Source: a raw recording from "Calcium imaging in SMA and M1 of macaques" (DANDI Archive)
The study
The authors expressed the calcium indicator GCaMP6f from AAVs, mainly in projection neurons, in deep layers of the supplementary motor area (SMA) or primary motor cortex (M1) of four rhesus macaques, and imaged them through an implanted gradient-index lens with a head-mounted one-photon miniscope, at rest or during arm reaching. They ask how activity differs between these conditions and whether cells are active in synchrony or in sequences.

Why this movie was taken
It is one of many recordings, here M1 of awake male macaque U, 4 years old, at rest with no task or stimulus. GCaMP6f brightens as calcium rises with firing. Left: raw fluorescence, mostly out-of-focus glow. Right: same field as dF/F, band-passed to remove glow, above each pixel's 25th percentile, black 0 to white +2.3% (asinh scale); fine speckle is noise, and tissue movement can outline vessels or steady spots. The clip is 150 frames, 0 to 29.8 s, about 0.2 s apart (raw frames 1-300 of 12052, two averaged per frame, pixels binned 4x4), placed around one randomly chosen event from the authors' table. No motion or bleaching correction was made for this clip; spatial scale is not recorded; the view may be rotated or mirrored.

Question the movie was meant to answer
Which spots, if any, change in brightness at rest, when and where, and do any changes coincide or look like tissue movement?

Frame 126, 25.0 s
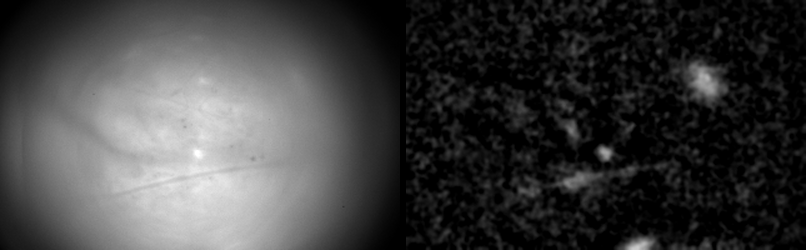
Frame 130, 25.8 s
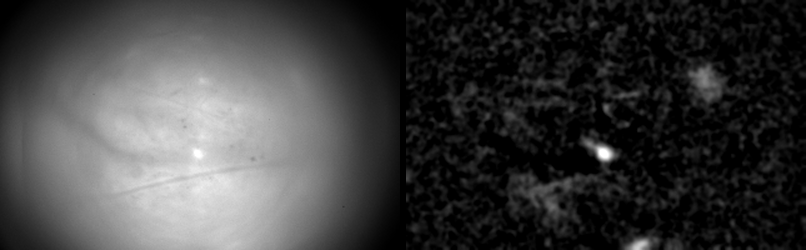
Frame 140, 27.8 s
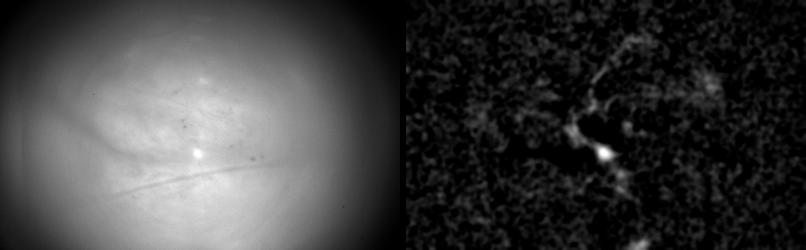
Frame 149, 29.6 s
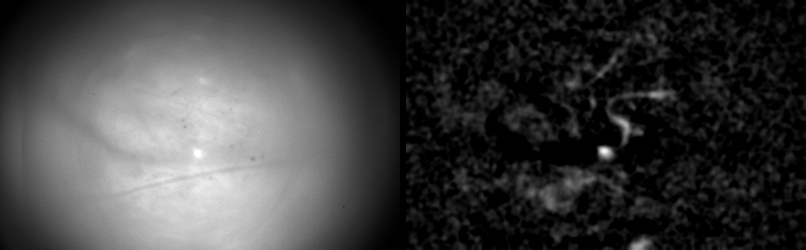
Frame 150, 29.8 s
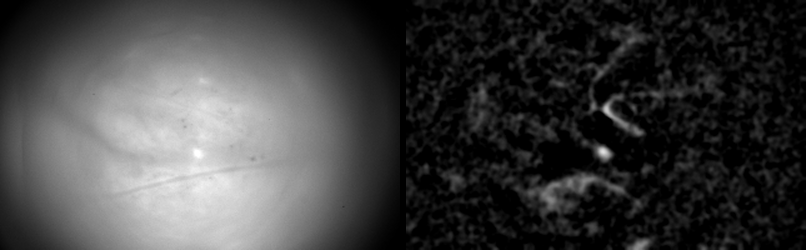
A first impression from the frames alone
Label-free capillary traffic beside an active neuron, with segments travelling and switching route. Seen: from about 27 s a thin winding path lights up piece by piece. It is nearly continuous down to the soma at 28.0 s and reduced to curved segments on two separate paths at 28.8 s. By 29.6-29.8 s a hook on the neighbouring loop dominates. Parts of the same loop appear to flash earlier (3.4, 19.8, 21.2, 23.8 s), but never so completely. Established: haemoglobin absorbs light, so a stretch of plasma without red cells should look bright against the glow. Inference: deep primate capillaries may be perfused intermittently, and the switch may follow a brief plug at a junction, such as a white cell. It occurs while the adjoining soma is persistently bright, so local flow control is conceivable. A rival is a calcium wave in a dendrite or glial process, because one path ends at the soma.

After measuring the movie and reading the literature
Blood gaps travel a tiny vessel passing a neuron
In one 30-second recording from a resting monkey's motor cortex, flickering threads beside a glowing neuron are very probably blood moving one way through a tiny looping vessel, visible without blood dye because stretches with fewer red cells seem to block less light; no blockage or change of route was detected.

What cannot be tested here comes first. There is no second wavelength, no blood dye and only the opening 30 s of a 20-minute recording. That haemoglobin makes the contrast, and that the clear segment is plasma or a white cell, are inferences. The event was seen once.

The winding threads are real and very probably blood. In the last three seconds, segments light up on two curved paths beside a bright soma. In the registered raw panel they rise by 0.4 to 0.5% while flanking tissue stays flat and the field shifts by at most 0.17 px.

The main evidence is direction. On 2 of 2 paths traffic is one-way before the event as well: toward the soma on the left, away from it on the right. None of 200 displaced copies of either path gave as strong an effect. A clear segment is followed by one darker than the median, as varying red-cell content would give. A dendrite or glial process would hardly carry such traffic in on one side and out on the other. The left path lies on a static dark line; the right one does not, a real weakness.

The apparent switch has a simpler reading. Speed is 16 to 21 px per frame in every window on both paths, although a halt of less than a second could be missed. Before the event, the lower left path predicts the right one at the expected delay: 10 of 10 segment pairs, score 0.20 against at most 0.075 in 300 shifted controls. The upper left path does not, 0 of 5 pairs, perhaps because another vessel joins near its bend. The fitted hidden gap, 10-20 px, is shorter than the 26 px between the ends, within one frame of travel. Series flow past the soma is therefore likely (about 80%), and two vessels fed from one source remain possible.

The soma became bright seconds before the path and was unrelated to it earlier, so flow control by this neuron has no support. The right path does correlate negatively with a neighbouring soma (-0.33), unexplained.

Flicker along dark vessels is visible in two other recordings of this monkey, yet only 1 of 7 segments traced there showed clear one-way flow of this speed. Two movies from other animals show hardly any. The result therefore belongs to this clip.

The passages read of the source paper mention vessels only as profiles to discard. The nearest opened paper followed red cells with a miniature microscope in dye-enhanced mouse ear vessels. What may be new is modest: flow read without dye from a macaque calcium recording, next to a neuron. Averaging smears segment length, and the clip's end cuts off the dark stretch, but neither would create the directed travel. Kymographs of the full 10 Hz recording would test it.

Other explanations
1. Plug and route switch (first reader), about 8%. Against: speed 16-21 px/frame in every window; B's brightening follows A's by about the travel time. For: A empties as B peaks; steps of the bright peak are uneven (12-28 px) and speed in frames 131-140 is slightly low (16-17). A halt shorter than a second is not excluded.
2. Two separate vessels fed by a common source, about 12%. For: upper A fails to predict B; no visible link across the soma. Against: the lag grows along the path and the score for lower A far exceeds shifted controls.
3. Calcium wave in a dendrite or glial process, about 5%. For: A ends at the soma; r = 0.55 over the clip; B has no dark line. Against: r = -0.14 before the event; soma bright from about frame 117, A from 134; segments below the median travel; traffic runs into one side and out of the other.
4. Tissue movement, about 2%. Against: at most 0.17 px in these frames. Registration lowers the residual variance only from 0.306 to 0.299, so movement explains little, but local deformation was not measured.
5. Display or filter artefact, about 1%. Against: present in the left raw panel with a different baseline (median). Our own band-pass can add a faint dark rim, but a dark segment only behind the bright one, about half as strong, is not what a symmetric filter gives (inference).
6. Local flow control by the soma: no support in this 1 event; speed unchanged.

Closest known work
Nearest opened: PMC6327063 (keyword passages). Same: a miniature microscope, red cells followed within single vessels, velocity and direction computed. Differs: mouse ear, dye-enhanced vessels, high-magnification adaptor; cortical haemoglobin imaged with separate LEDs. Left as new: no blood dye or extra channel, awake macaque deep M1, same calcium recording as an adjacent neuron.
PMC13345946 (keyword passages): head-mounted miniscope; same in modelling haemoglobin absorption within the GCaMP signal; differs in correcting it away over a 3 mm mouse field.
PMC11045747 (keyword passages): flow speed maps with GCaMP in mouse; differs in injected dye-labelled red cells at 400 Hz.
PMC6750893 (keyword passages): uneven division of red cells at branches and fluctuating distribution, a ready source of gaps; simulation plus two-photon with labelled plasma.
PMC12340613 (keyword passages): spontaneous capillary stalls of seconds in mouse cortex; no stall detected here.
PMC9204343 (abstract only): activity-dependent reopening of plugged capillaries; not shown here.
Ten searches of titles and abstracts found no paper reading small-vessel flow from the glow of a primate calcium miniscope; they cannot show there is none.

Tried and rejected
- Path and soma brightness as evidence for a process: r = 0.55 (A) and 0.42 (B) over the clip, but -0.14 and 0.02 before the event; rejected as two late episodes coinciding.
- Static dark line under the paths: A and C pass, B fails.
- First registration and first series test stopped on code errors; redone (then 16, 36).
- Brightest point as tracker on B: jumps, so gives no speed.
- Pooled darkness against flicker: darkest tenth flickers more in 3 of 3 U movies, hardly in 2 of 2 others; somas contaminate it, supportive only.
- In rec_16120186 the traced vertical vessel shows slow contents going one way and back, with a growing bright slug; not pursued, because field drift was not separated. The horizontal segment with one-way asymmetry there shows no obvious streak by eye in a check.
- Excerpting and averaging: the clip ends at frame 150, so the dark stretch was not followed through B. Two raw frames are averaged, so a moving object smears by up to about 20 px and the segment's true length is unknown. Neither would create one-way travel over six frames.
- Absolute speed not given: scale not recorded.

